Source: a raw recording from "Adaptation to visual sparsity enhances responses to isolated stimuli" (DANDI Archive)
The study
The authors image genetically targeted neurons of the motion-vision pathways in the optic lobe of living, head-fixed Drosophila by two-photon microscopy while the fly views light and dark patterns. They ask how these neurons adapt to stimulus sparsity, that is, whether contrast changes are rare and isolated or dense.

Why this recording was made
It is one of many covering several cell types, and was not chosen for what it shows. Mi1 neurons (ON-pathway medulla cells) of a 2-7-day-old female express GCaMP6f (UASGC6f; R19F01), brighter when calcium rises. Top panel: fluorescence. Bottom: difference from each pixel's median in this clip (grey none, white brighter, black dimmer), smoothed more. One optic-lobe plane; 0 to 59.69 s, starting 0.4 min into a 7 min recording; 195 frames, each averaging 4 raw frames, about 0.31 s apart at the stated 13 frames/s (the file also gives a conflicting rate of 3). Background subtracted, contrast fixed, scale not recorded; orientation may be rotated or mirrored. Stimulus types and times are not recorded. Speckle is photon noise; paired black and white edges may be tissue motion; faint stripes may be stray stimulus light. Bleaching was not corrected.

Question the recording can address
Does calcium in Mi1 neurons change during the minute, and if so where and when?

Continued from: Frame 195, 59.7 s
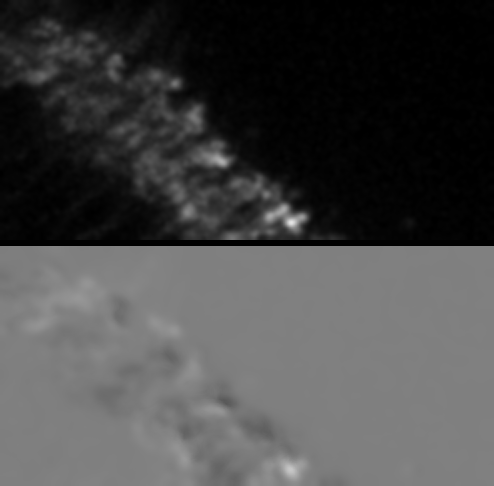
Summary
Mi1 neurons, one per medulla column, carry the ON signal to T4 motion detectors. In earlier work, light reduces glutamate release from L1, freeing Mi1 from inhibition, with GABA also contributing [PMC6845231]; GCaMP6f reports the resulting calcium rise. In this movie calcium showed two patterns along the sampled row. Nine brief waves, about 6 s apart, each recruited most columns and crossed the row in about 0.5-0.7 s, in strictly alternating directions. They ran from the far end to the tip at about 5.2, 17.6, 30.1, 42.6 and 54.6 s, and from the tip to the far end at about 10.8, 23.9, 36.0 and 48.3 s. Between waves, small groups of columns changed independently: a middle strip was high from the start and weakly so until about 10 s, the far end from 4.0 to about 8.3 s, another strip from 33 to about 48 s, the tip half for several seconds after 42.8 s, and a narrow column on and off from 44.3 to about 52 s. A bright edge crossing visual space in alternate directions, plus local contrast changes, probably drove this.

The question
Yes, Mi1 calcium changes during the minute, and the movie shows this clearly. Opposite changes along the row (17.2 and 29.8 s against 43.7 s) rule out bleaching or a uniform gain change as the whole explanation. The 42.2-42.8 and 54.2-55.1 s frames best show a far-to-tip wave, 35.4-36.3 s the reverse, and 33.2-35.4 s sustained activity in a few columns. Small signals, especially paired light and dark edges, and much of the fine pattern in the first 1.2 s, may include tissue displacement. Cause is only partly addressed: without stimulus records, light drive, adaptation and sparsity effects cannot be separated. If the conflicting rate of 3 frames/s is right, every interval lengthens about fourfold, weakening my comparisons with GCaMP6f decay.

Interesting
The waves repeat in form only every fourth one, about every 25 s: waves four apart are much more alike in timing and strength along the row (mean correlation 0.87) than neighbours or alternate waves (about 0.5-0.6). The tip half responds weakly in the tip-led waves at 23.9 and 48.3 s but strongly at 10.8 and 36.0 s, and the far end weakly in the far-led waves at 17.6 and 42.6 s. This could be a retinotopic readout of edges shown in four directions, two of each pair crossing the row alike. Recurrence and alternation are well supported; the four-direction reading is a guess. Mapping receptive fields and aligning the stimulus log would test it.

Calcium persisted very differently in the same columns: the tip half largely cleared within about a second after 30.2 s but stayed high for several seconds after 42.8 s. Extra local light drive is likeliest, since Mi1 calcium holds a plateau under steady light [PMC6845231]; slower adaptation or altered inhibition is possible. I am confident of the difference, not its cause. Identical isolated flashes given against sparse and dense backgrounds, with L1 glutamate imaged, would separate these.

The tip rose again about 2 s after the far-to-tip waves of 5.2, 30.1 and 54.6 s, at 7.1, 32.6 and 56.6 s, but not after those of 17.6 and 42.6 s. A second stimulus feature in the same 25 s cycle fits better than release from inhibition, which should follow every such wave. Confidence is low: three cases, with striping near one. Repeated single-edge trials would test it; removing GluClα from Mi1 alone may not, because earlier work found its ON responses intact [PMC6845231].

